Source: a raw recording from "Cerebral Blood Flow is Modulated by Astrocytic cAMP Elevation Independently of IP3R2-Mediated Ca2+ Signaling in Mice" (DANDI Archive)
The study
Astrocytes wrap the brain's blood vessels. The authors ask whether raising astrocyte cAMP changes vessel diameter, and whether this needs calcium release through the IP3 receptor type 2. In test mice, cortical astrocytes express bPAC, an enzyme that makes cAMP under blue light.

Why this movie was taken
It is one of many recordings, from the control group for the bPAC mice; what the controls express instead of bPAC is not stated. Male C57BL/6j mouse, about 10 weeks, under ketamine-xylazine. Somatosensory cortex is seen from above by one-photon macroscope (560 nm excitation). A red astrocyte calcium indicator brightens as calcium rises; vessels are dark and single cells are not resolved. Left: fluorescence. Right: smoothed brightness change from the first 14 s (mid-grey none, white brighter, black dimmer; -20% to +20%). Blue light is on from 14.2 to 17.2 s; an even flash then is light leaking into the camera. The clip is an excerpt (raw frames 255-704 of 1600), 3 raw frames averaged per frame, about 0.6 s apart, 0 to 89.4 s. Motion and bleaching are uncorrected; blood volume, movement and bleaching also alter brightness. Scale not recorded; the view may be rotated or mirrored.

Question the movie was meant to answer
In a control mouse, does the astrocyte calcium signal change around a 3 s blue-light pulse, and if so when and where?

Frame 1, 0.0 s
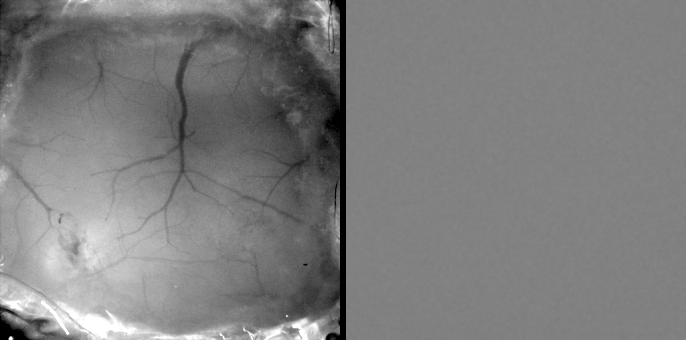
Astrocytes tile this patch of somatosensory cortex, and their endfeet ensheathe the vessels that branch across its surface and dive into it. In astrocytes generally, Gq-coupled receptors such as those for noradrenaline drive IP3 production, and IP3 receptor type 2 then releases calcium from the endoplasmic reticulum. cAMP is a separate messenger, made by adenylyl cyclases, and the study asks whether it reaches vessel tone through that calcium store. This mouse is a control, so the coming blue pulse should test what light alone does, through heating, retinal stimulation or the indicator's own photophysics, presumably without bPAC-made cAMP.

At present the astrocyte network is at rest on this scale. The indicator gives a diffuse glow pooled from many cells and their fine processes, stronger in some regions, which probably reflects uneven expression or illumination more than calcium level. A large surface vessel and its branches stand out dark because blood carries no indicator and haemoglobin absorbs the excitation light; artery or vein cannot be told here. The dark spot with a bright surround beside a lateral vessel may be an injection site or small bleed. The change map is evenly grey, so no region departs from baseline, though this frame belongs to that baseline and small single-cell events would be averaged away.

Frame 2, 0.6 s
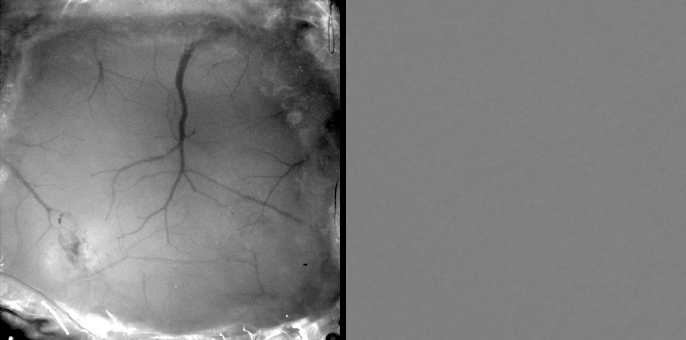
The astrocyte network stays at rest over this 0.6 s step: the change map remains evenly grey, with only fine-grained noise, and no patch of cortex or vessel border brightens or dims. The surface vessels keep the same course and apparent width, so neither a pooled calcium rise nor a visible shift in vessel calibre is under way.

That is not surprising on this timescale. In astrocytes generally, IP3-driven calcium signals take about a second or more to build and several seconds to decay, and ketamine-xylazine probably makes them rarer still, since xylazine suppresses noradrenaline release and anaesthesia is known to quieten astrocyte calcium. Isolated events in single processes could still be occurring below what this pooled signal can show. The blue pulse is more than 13 s away, so this stillness serves as the reference for judging it.

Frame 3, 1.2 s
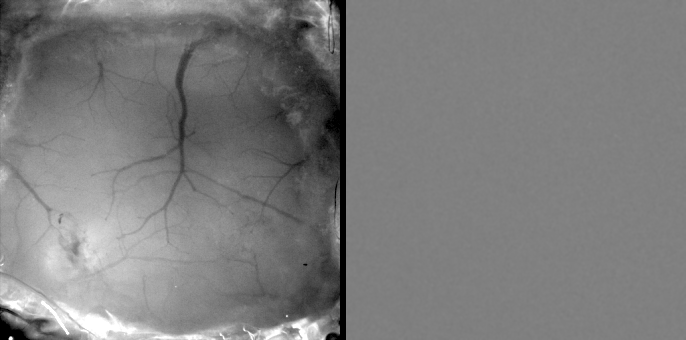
The astrocyte network remains at rest, with no pooled calcium change between 0.6 and 1.2 s: even where the change map differs most between the two frames, it holds only fine grain of the size that flickers from frame to frame. The vessels and the cortex along them also stay at baseline, so neither endfoot calcium nor local blood volume is shifting enough to register.

The evenness across the whole window adds something. A surge of noradrenaline, which in awake mice can raise calcium across much of the cortical astrocyte population at once, would lift the map broadly, and nothing like that has begun. Heartbeat and breathing probably still move blood and tissue slightly, but averaging raw frames would blunt such fast pulsations, and no paired bright and dark vessel edges betray a shift of the brain.

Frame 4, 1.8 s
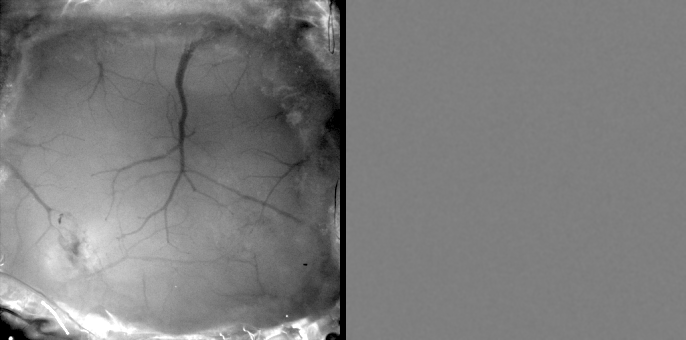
The astrocyte population stays at its resting calcium level through 1.8 s: the change map keeps only fine grain, and the small differences from 1.2 s do not gather into a patch or follow a vessel. The surface vessels also hold their apparent width, with no sign of dilation or constriction at this resolution.

The quiet stretch is now about as long as an IP3-driven rise typically needs to build, so a broad release that had begun at the start of the clip should be emerging by now. It is still too short to judge vasomotion, the slow rhythmic change in arteriole tone that in mouse cortex cycles roughly every 10 s. That rhythm could alter haemoglobin absorption and so mimic a small calcium change, which makes the rest of the pre-pulse period useful for seeing how far the signal drifts unprovoked.

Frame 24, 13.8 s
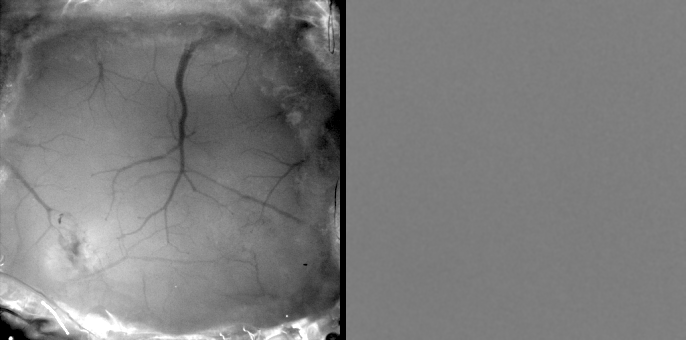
The astrocyte population is still at its resting calcium level just before the blue pulse. From 1.8 to 13.8 s the pooled cortical signal stays within about 0.4% of its average, with no patch growing and no vessel standing out, so no widespread calcium event came and went in between. The main surface vessel keeps its apparent width to within about 1%.

Because the reference is the average of the first 14 s, steady bleaching or a slow rise in pooled calcium would leave the early and late frames on opposite sides of grey. The cortex does drift this way very slightly, losing roughly 0.2% more than the non-brain margins over the baseline, which suits slow bleaching of the indicator under the 560 nm light. Vasomotion, which could mimic a small calcium change through haemoglobin absorption, makes no visible cycle here; damping by anaesthesia is one possible reason. Events confined to single cells remain below what this pooled signal can show. With the pulse 0.4 s away, a later lasting change would start from a nearly flat baseline.

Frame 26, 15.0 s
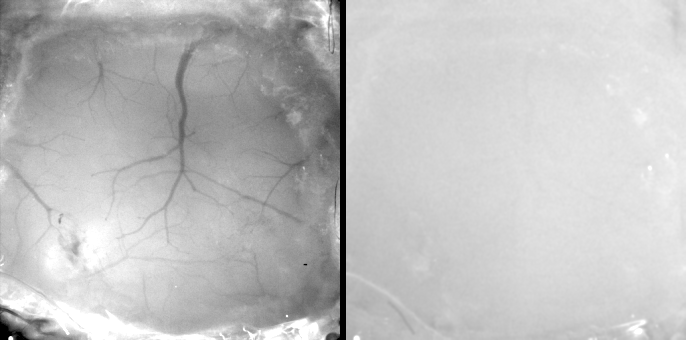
The blue pulse has begun, and the sudden brightening is mostly light reaching the camera rather than evidence that astrocytes have released calcium. The change map jumps from mid-grey at 13.8 s to pale across the whole window by 14.4 s. A rise built by IP3 receptors would need longer and would be expected to start in patches, whereas this step also covers the non-brain margins, where small points are brightest.

A second, smaller component belongs to the tissue: between 14.4 and 15.0 s central cortex gains about another 0.9%, against only about 0.2% at the margins. Extra light alone should not keep growing in the cortex only. Blue light reversibly brightens some red indicators without calcium, notably those built on mApple (PMC4846379), so photoswitched indicator is probably the cause; which indicator this is was not stated, and a small calcium rise could look similar.

The large surface vessel shows faintly darker in the map. Haemoglobin absorbs blue strongly, so some added light has probably been scattered by tissue or is autofluorescence. The vessels keep their apparent width. A large calcium rise could still show as a ramp above the added light, while a small one would be hidden; what remains after 17.2 s will be the test.

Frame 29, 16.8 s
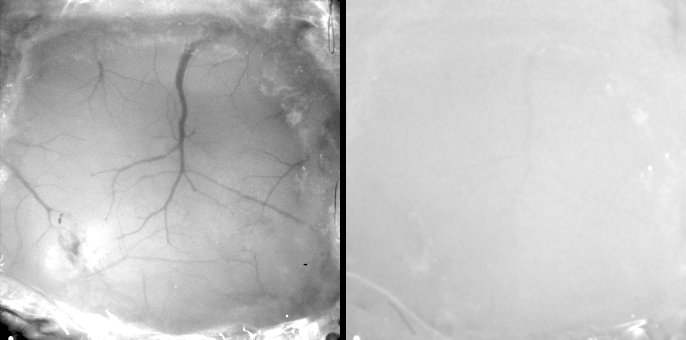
The astrocyte network shows no clear calcium response building during the blue pulse. After the initial step and its small cortical addition, the change map stays on a pale plateau from 15.0 to 16.8 s, level to within about 0.3%, and no patch of cortex grows or spreads. The plateau is not saturated, so a sizeable rise would still climb above the added light: in a bPAC mouse from the same study the pooled signal goes on rising by about another 30% during the same 3 s. A small or slow rise could still be hidden beneath the leaked light.

The main surface vessel and some branches stay faintly darker in the map than the surrounding cortex, by roughly half a percent throughout. Haemoglobin absorption of the scattered light probably explains this better than dilation, since vessel width does not visibly change and the shadow was there from the first lit frame. Light-evoked blood-volume changes can begin within a second or two in mouse cortex, so a slight contribution remains possible.

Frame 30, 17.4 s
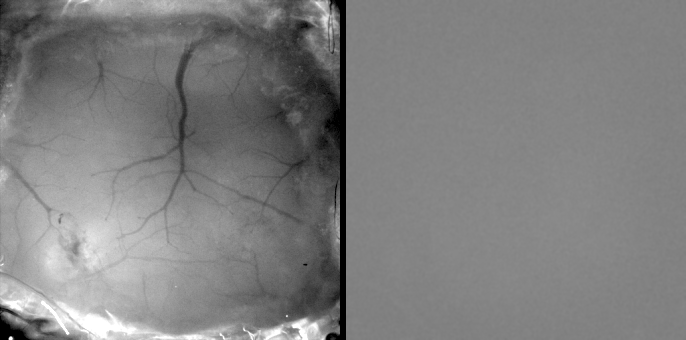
The astrocytes come out of the blue pulse with their signal close to the resting level, but not quite at it. The change map drops from its pale plateau at 16.8 s to nearly grey at 17.4 s, just after the light ends. A calcium rise of the plateau's size would normally take seconds to be pumped back into stores and out of the cells, so this abrupt fall confirms that the plateau was mostly leaked light.

A trace remains in the tissue: central cortex is still about 1% above baseline while the non-brain margins are at about 0.2%. Lingering blue light should raise the margins as well, so the residue comes from fluorescence in the cortex. It has the same distribution as the small extra rise at 14.4 to 15.0 s, which fits red indicator that blue light has photoswitched and that is now relaxing. A slight, brief calcium rise cannot be excluded from brightness alone.

The faint vessel shadows almost vanish along with the light, which supports haemoglobin absorbing the added blue and weakens the blood-volume alternative, since a dilation would outlast the pulse. The surface vessels keep their apparent width. A slower response is still possible: astrocyte calcium and vessel tone can both lag a stimulus by several seconds.

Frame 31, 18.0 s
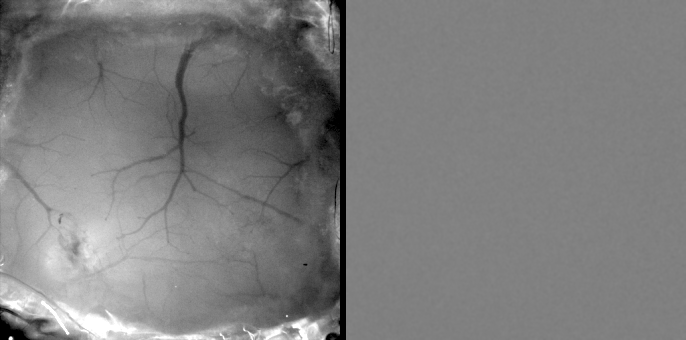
The astrocyte population settles back toward its resting level by 18.0 s. The small residue left by the pulse falls from about 1% to about 0.2% in central cortex within one frame step, while the non-brain margins, which held only about 0.2%, lose far less. The decline is therefore a tissue one, strongest where the residue was strongest, and not a last trace of blue light in the camera.

A fall to about a fifth in 0.6 s is fast for astrocyte calcium, which in general takes several seconds to be cleared, and it is smooth over the cortex with no cell-sized or vessel-border patches leading or lagging. Relaxing photoswitched indicator fits better, although a very brief, weak calcium rise shared by the whole population would look much the same.

The surface vessels keep their apparent width, and no dark vascular pattern suggests a blood-volume increase. Slower responses remain possible over the coming seconds.

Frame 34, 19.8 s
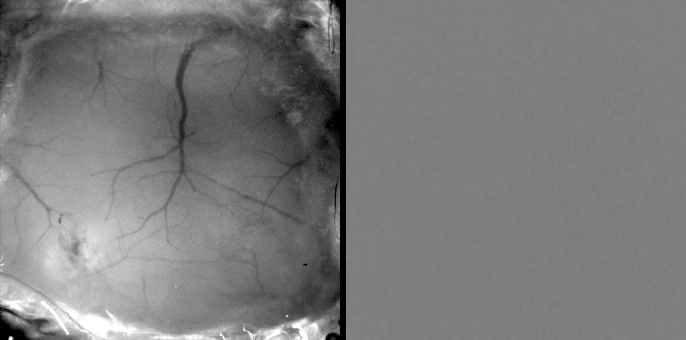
The astrocyte population stays at its resting calcium level through 19.8 s, 2.6 s after the pulse ended and 5.6 s after it began. The change map is evenly grey from 18.6 s onward. It is about half a percent darker than at 18.0 s, the end of the brief post-pulse residue, and no patch of cortex or vessel border stands out.

This is now long enough for an IP3-driven release triggered early in the pulse to have built up, so a broad, prompt response looks unlikely. A delayed or sparse one remains possible.

The vessels are informative too. In other work, strong blue light alone dilated cortical arterioles in mice without any opsin, within seconds and without raising astrocyte calcium; in olfactory bulb it dilated surface arterioles and left veins unchanged (PMC5290324). Here the surface vessels keep their apparent width, and no dark branching pattern suggests extra haemoglobin. This light dose therefore causes no blood-volume change large enough to register so far, although the main vessel may be a vein, and a dilation of a few percent in the finer branches would be hard to see.

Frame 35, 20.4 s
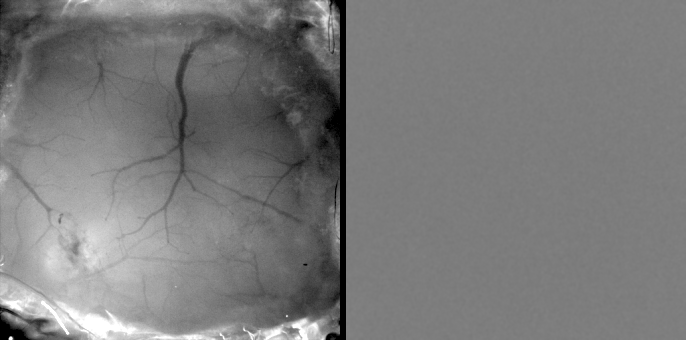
The astrocyte population stays at its resting calcium level at 20.4 s, 3.2 s after the pulse ended. The change map differs from 19.8 s only by fine grain and a shift within flicker, with no patch or vessel border emerging, and the surface vessels keep their apparent width.

One way a real response could hide is by cancellation: a modest calcium rise would brighten the indicator while extra blood absorbed more of the excitation and emitted light. The two would have to match in size, timing and place to leave the map this even. Blood-volume changes usually follow the vascular tree, whereas astrocyte calcium varies with cell activity, so some mottling would be expected. A flat signal is therefore more simply read as little change in either, though small, matched changes cannot be ruled out. Later responses remain open.

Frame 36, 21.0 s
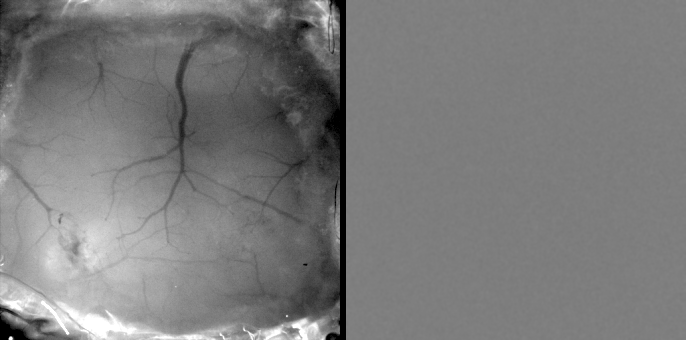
The astrocyte population remains at its resting calcium level at 21.0 s, 3.8 s after the pulse ended. The change map differs from 20.4 s only in fine grain, even where the two differ most, and the surface vessels keep their course and apparent width.

The continued flatness also bears on heating, one of the light effects this control should expose. Warming generally dims fluorescent proteins by about a percent or so per degree and can relax arterioles, so strong heating should have left a fading dark patch after the pulse. None is seen, although a warming of a fraction of a degree would be lost in the flicker. In test mice, bPAC is known to stay active for several seconds or more after blue light ends and cAMP takes time to be broken down, so the coming period still matters for the comparison.

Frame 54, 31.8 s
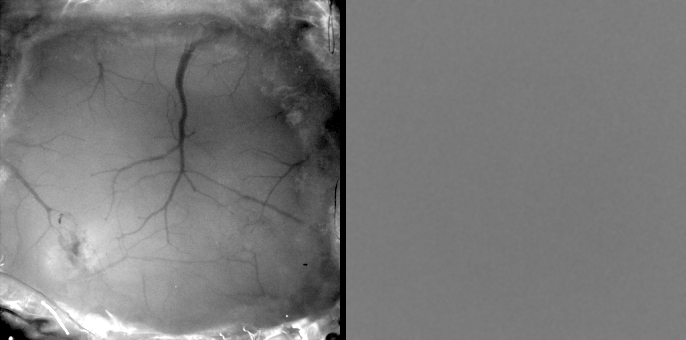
The astrocyte population shows no calcium rise 14.6 s after the pulse ended; if anything, its signal has slipped slightly below the resting level. Central cortex is about 0.8% darker at 31.8 s than at 21.0 s, and it got there by a gradual slide through the frames between, with no transient rise. The non-brain margins dim by about half as much, and no vessel pattern appears.

The share lost at the margins as well points to a slow fall in lamp output, and the extra loss in cortex to gradual bleaching of the indicator, probably the simplest causes. The cortex loses signal relative to the margins about twice as fast as it did before the pulse, an excess of only about 0.2% in all. A small rise in blood volume in the unresolved capillary bed, or a slight fall in astrocyte calcium, could produce that, but the surface vessels keep their apparent width, so dilation has no direct support. A weak delayed effect of light therefore cannot be excluded, and its further course should help. Events in single cells would be averaged away.

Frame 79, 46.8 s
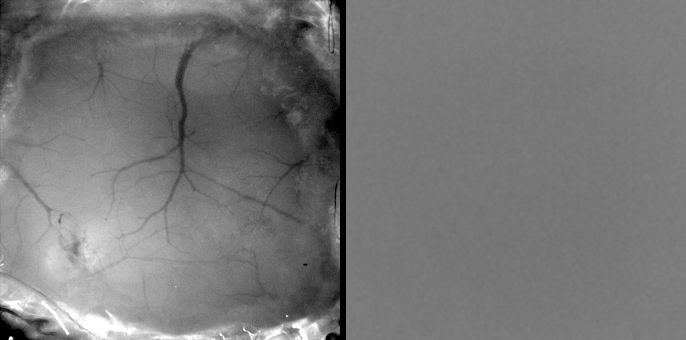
The astrocyte population shows no delayed calcium rise at 46.8 s, about 30 s after the pulse ended, and its signal stays slightly below the starting level. Central cortex is only about 0.3% darker than at 31.8 s, and the frames between hold no transient. No patch appears beyond a faintly paler spot beside the lateral dark spot, and the surface vessels keep their apparent width.

The dimming has slowed because the non-brain margins have almost stopped dimming, so part of the earlier loss was probably lamp output. Measured against the margins, the cortex keeps losing signal at about 1% per minute, the same rate as before the pulse. A loss that was already under way, and that continues unchanged, fits slow bleaching better than a light-evoked blood-volume increase, which would usually have reversed by now. A lasting small change in capillary blood or resting calcium could add to it without being separable.

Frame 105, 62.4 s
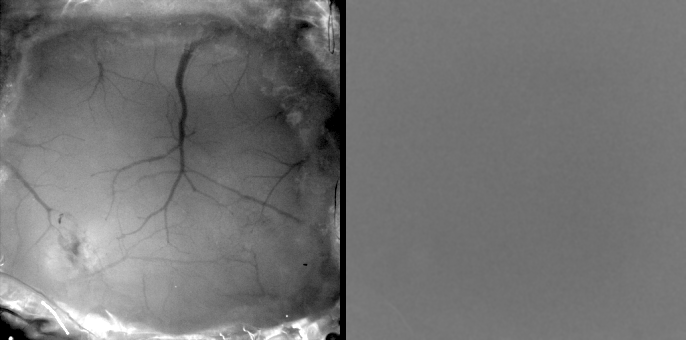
The astrocyte population still shows no delayed calcium rise at 62.4 s, 45 s after the pulse ended, and its indicator signal has slipped further below the starting level. Central cortex is about 1% darker than at 46.8 s, by a slide through the frames between with no transient. No vessel pattern appears, and the surface vessels keep their apparent width.

Much of this step is shared by the non-brain margins, which dim by about 0.7%, so a slow fall in lamp output probably contributes; neither a blood-volume rise nor a calcium fall would readily dim those edges. The additional loss in central cortex continues at about 1% per minute, with no change of pace this long after a 3 s pulse, which favours cumulative bleaching under the steady 560 nm light. A small tissue component remains possible. A faint curved line at the rim suggests slight movement, but the brain as a whole has shifted by only a few hundredths of a pixel, too little to mimic or hide a response.

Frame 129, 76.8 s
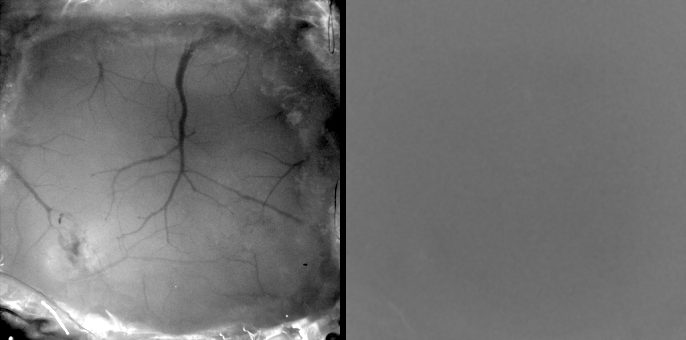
The astrocyte population still shows no delayed calcium rise at 76.8 s, about 60 s after the pulse ended, while its indicator signal continues a slow loss. Central cortex is darker than at 62.4 s by about 0.7%, again without a transient in the frames between.

The dimming is clearly uneven, nearly twice as deep over central cortex as at the margins. A fall in lamp output would dim everything by the same fraction, so it cannot be the sole cause. Bleaching of the indicator fits the excess: it is deepest in the same tissue that brightened briefly under blue light, which is probably where indicator is richest. A small rise in capillary blood or fall in resting calcium could add to it.

A faint paler trace lies along the main vessel, about a quarter of a percent above its flanks, and a stronger paler patch lies at the lateral dark spot, about 0.6% above the tissue around it. The patch has grown steadily along with the dimming, so it probably marks fluorescence that bleaches less. The vessel trace could be the same, slight movement or slight constriction, but the vessel's apparent width is unchanged to within about 1%.

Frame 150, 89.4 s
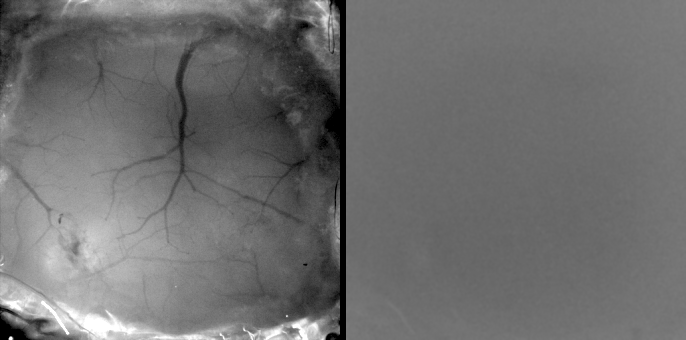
The astrocyte population reaches 89.4 s, 72 s after the pulse ended, without a visible delayed calcium rise, while its indicator signal stays about 3.3% below the starting level in central cortex and about 1.8% below at the margins. The change map is nearly level with 76.8 s, and the surface vessels keep their apparent width. The margins even recover slightly, so lamp output has probably steadied, while the cortex keeps losing relative to them at about 1% per minute. This continues to fit bleaching best, though a small fall in resting calcium or rise in capillary blood could contribute.

The paler patch at the lateral dark spot persists, about 0.7% above its surroundings, so that tissue has lost less signal and not gained any. It also held less of the brief post-pulse residue than its neighbours, as expected if stable autofluorescence around an injection site or bleed replaces part of the indicator; this makes a local calcium rise less likely. The pale trace along the main vessel has faded.

This control shows leaked light during the pulse, a brief residue of about 1% in the cortex just after it, probably photoswitched indicator, and slow dimming. It shows no identifiable astrocyte calcium response. Sparse or single-cell events could have been missed.

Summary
Cortical astrocytes wrap the vessels with endfeet. In astrocytes generally, IP3 receptor type 2 releases stored calcium; cAMP is a separate messenger that bPAC makes in test mice. In this anaesthetised control, the pooled astrocyte calcium signal stays within about 0.4% of baseline from 0 to 13.8 s. The map jumps pale by 14.4 s, holds a plateau through 16.8 s and falls nearly to baseline at 17.4 s. A step this square, extending to non-brain margins, is mostly leaked blue light, not calcium release and reuptake. A smaller part belongs to the cortex: it gains about 0.9% between 14.4 and 15.0 s, is still about 1% up at 17.4 s when the margins are at 0.2%, and is gone by 18.6 s. Photoswitching of the red indicator is the likeliest cause.

Afterwards the astrocytes show no identifiable calcium rise. Their signal sinks slowly and ends about 3.3% down in central cortex and 1.8% down at the margins at 89.4 s. The cortex loses about 1% per minute relative to the margins, before the pulse as well as from about 32 s on, so indicator bleaching is probably the main cause, with uneven lamp output shared by the whole window. The main surface vessel keeps its apparent width to within about 1%.

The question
Largely answered. I see no sustained or spreading astrocyte calcium response, before or after the pulse, in any part of the cortex, and every frame was examined. After 18.6 s no local transient stands out; an added test event of 1% lasting about 5 s was clearly recovered, one of 0.5% barely. A bPAC mouse from the same study shows what a response looks like: its signal climbs during the pulse to about 50% above baseline and is still about 10% up at 21 s. The brief cortical residue at 17.4 to 18.0 s follows the pulse in time and place, and appears at about 1% in other controls given 1 s or 3 s of light. Its speed suggests photoswitching, but brightness alone cannot exclude a very small calcium rise, and leaked light could hide another during the pulse. The later dimming cannot be assigned to calcium. One control also cannot show what bPAC does.

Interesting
1. The cortex brightens slightly during blue light and loses this within about a second, in the same tissue that later dims most. Both probably map the indicator. High confidence in the pattern, moderate in photoswitching, which mApple-based indicators show (PMC4846379). Test: repeat with a calcium-insensitive version of the indicator, or with calcium release blocked.

2. From 21 to 32 s the cortex dims relative to the margins about twice as fast as before the pulse, an excess of only about 0.2%. Slightly more capillary blood or lower resting calcium could do this. Low confidence. Test: record without blue light, and add a haemoglobin-absorption channel.

3. Tissue at the lateral dark spot loses less signal, with a difference that grows steadily to about 0.7%. Stable autofluorescence from injury probably explains it, since this tissue also shows less of the post-pulse residue. Moderate confidence in the pattern, low in the cause. Test: image it with two-photon microscopy, then stain for GFAP and blood products.

4. No rhythm near 10 s appears, as vasomotion might produce through blood absorption; pooled cortical cycles near 0.1 Hz are below about 0.1%. Anaesthesia may damp it, or pooling may cancel vessels out of phase. Test: measure arteriole diameter directly in awake and anaesthetised mice and compare power near 0.1 Hz.

